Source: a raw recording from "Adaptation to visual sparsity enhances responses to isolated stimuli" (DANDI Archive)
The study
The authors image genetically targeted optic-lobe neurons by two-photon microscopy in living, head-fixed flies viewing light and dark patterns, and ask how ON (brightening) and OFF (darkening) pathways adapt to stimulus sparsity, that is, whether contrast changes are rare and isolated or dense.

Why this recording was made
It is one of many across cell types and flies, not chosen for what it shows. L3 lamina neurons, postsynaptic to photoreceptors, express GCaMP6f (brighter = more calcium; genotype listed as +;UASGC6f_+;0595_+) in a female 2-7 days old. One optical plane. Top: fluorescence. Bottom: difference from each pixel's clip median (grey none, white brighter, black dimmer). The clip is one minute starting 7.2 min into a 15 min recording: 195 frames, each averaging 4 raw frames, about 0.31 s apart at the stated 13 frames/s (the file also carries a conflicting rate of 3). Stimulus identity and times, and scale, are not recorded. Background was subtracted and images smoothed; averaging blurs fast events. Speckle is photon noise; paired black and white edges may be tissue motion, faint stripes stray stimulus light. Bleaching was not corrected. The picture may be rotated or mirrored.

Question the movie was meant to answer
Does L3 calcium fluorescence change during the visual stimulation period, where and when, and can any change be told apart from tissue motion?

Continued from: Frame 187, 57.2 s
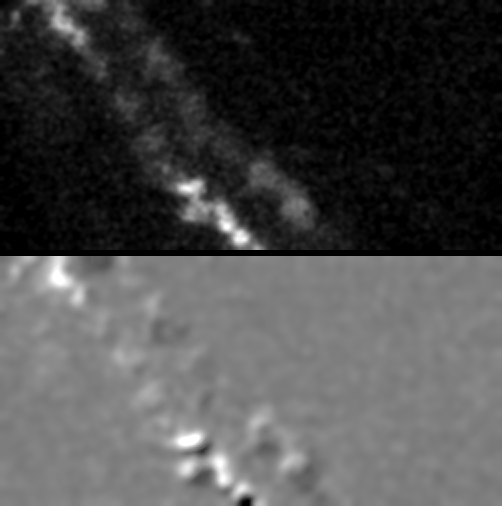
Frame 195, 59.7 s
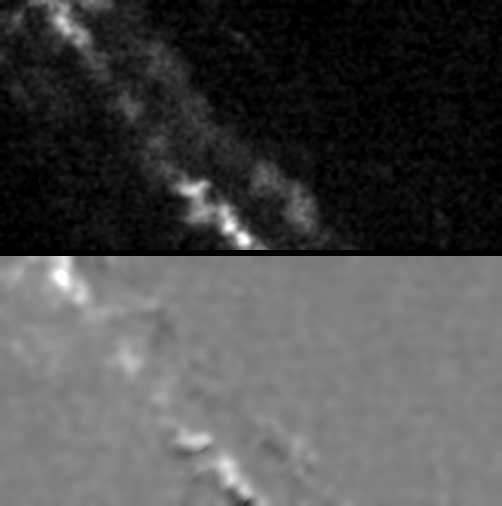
L3 processes along the bright band probably repeat their calcium pulse almost at once and then take in calcium again at the end. The far end and middle columns weaken within one frame, by 57.5 s, but at 57.8 s they are as bright as before, about 50% above the median at the far end and nearly 30% in the middle, with the brightest stretch about 14% up. The middle is back near its median by 58.2 s, and the far end is weakest at 58.5 s. The far end leads the next rise at 58.8 s, and by 59.4 to 59.7 s it is about 45% and the middle about 30% above their medians.

The offset changes little at 57.8 s, so that pulse is hard to explain by sideways motion. The paired edges on the brightest patches shrink and partly change sides by 59.4 to 59.7 s, so movement overlaps the last rise. The far end and middle nevertheless fill without matching losses, and the parallel band barely changes, so sideways displacement explains little there.

Across the minute, the recurring pulses in the same columns favour L3 calcium responses, perhaps to repeated darkening. The faint glow that again appears beside the band keeps focus a rival, and without stimulus times neither stimulus locking nor adaptation can be judged.

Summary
L3 neurons receive photoreceptor input. In other work, light releases histamine that hyperpolarises L3, while darkening relieves this inhibition, raising terminal calcium and transmitter release. Here GCaMP6f marks two bands. L3 axons innervate medulla layer M3 (PMC5854465), so the bright band may be a row of terminals; the parallel band is unidentified.

The bright band probably underwent about two dozen brief calcium rises. With displacement removed, the far end and middle columns gained about 20 to 50% over their medians, often with 10 to 17% in the brightest stretch. Peaks came at 2.8 to 3.1, 5.2, 6.2, 8.9, 10.2, 13.5, 19.1, 20.0, 25.5, 28.0 to 29.2 (three), 32.0, 33.5, 35.1, 37.8, 38.5, 42.2, 45.8, 49.5, 50.5, 52.6, 53.8, 57.2 and 57.8 s, with another from 58.8 s. Most faded within a second. The far end was low around 11.7 to 12.9, 15.7 to 18.5 and 21.2 to 24.9 s and the middle from 46.5 to 48.9 s; the far end stayed raised from 36.9 to 42.8 s. The parallel band stayed within about 7% of its median.

The tissue also moved, most plainly between 10.8 and 11.4 s. Repeated darkening could drive the pulses, but that is a guess.

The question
Yes for change and place, no for its cause. L3 fluorescence changes repeatedly throughout the minute along the bright band. The frame at 25.5 s is the best single case: separate patches gain light without matching losses in nearly still tissue. The pulses at 28.0, 35.1, 38.5 and 52.6 s are similar.

Sideways motion can be told apart. It moves both bands together, as at 11.4 s, and the measured shifts would by themselves change these patches by only about 1%. After realignment the far end and middle vary together (correlation 0.83), the brightest stretch follows them (0.6 to 0.7), and none tracks the size of the displacement. Focal shifts or tilt are less likely, because the parallel band hardly changes, but one plane cannot exclude them. The glow beside the band is weak evidence for them: in two other L3 recordings with little motion, labelled tissue beside a similar band rises and falls with it. Without stimulus times, the movie cannot show stimulus locking, OFF selectivity or adaptation, and the conflicting frame rate leaves all durations provisional.

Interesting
1. The bright band pulses without the parallel band, whose variation is about 3% against 16 to 18% in the far end and middle. In two other L3 recordings a neighbouring row of rounder patches also varies far less than the thin band. It could be another part of L3, another cell type or fluorescence unrelated to calcium. The difference is clear, its cause unknown. Volumetric imaging with a calcium-insensitive red marker and sparse labelling would identify it.

2. Columns differ in timing. The far end falls one frame before the middle after 13.5 s, the middle and brightest stretch rise without it at 20.6 s, the brightest stretch leads at 25.2 and 56.9 s, and the far end rises with little middle response at 49.5 s. Receptive-field position under a moving or local pattern, or local inhibition, could explain this. Confidence is moderate for the differences, low for any fixed order. Faster imaging with receptive-field mapping and full-field flashes would test it.

3. Pulses are irregularly spaced, about 0.6 to 5.6 s apart, with one raised phase of about 6 s at the far end. L3 gives sustained responses to dark steps (PMC8967382) yet also follows 1 Hz gratings (PMC11450186), so brief pulses do not contradict its physiology. Mixed brief and sparse contrast changes, spontaneous activity or movement-linked focus could explain them. Long dark steps, constant light and simultaneous recording of fly movement would distinguish these.

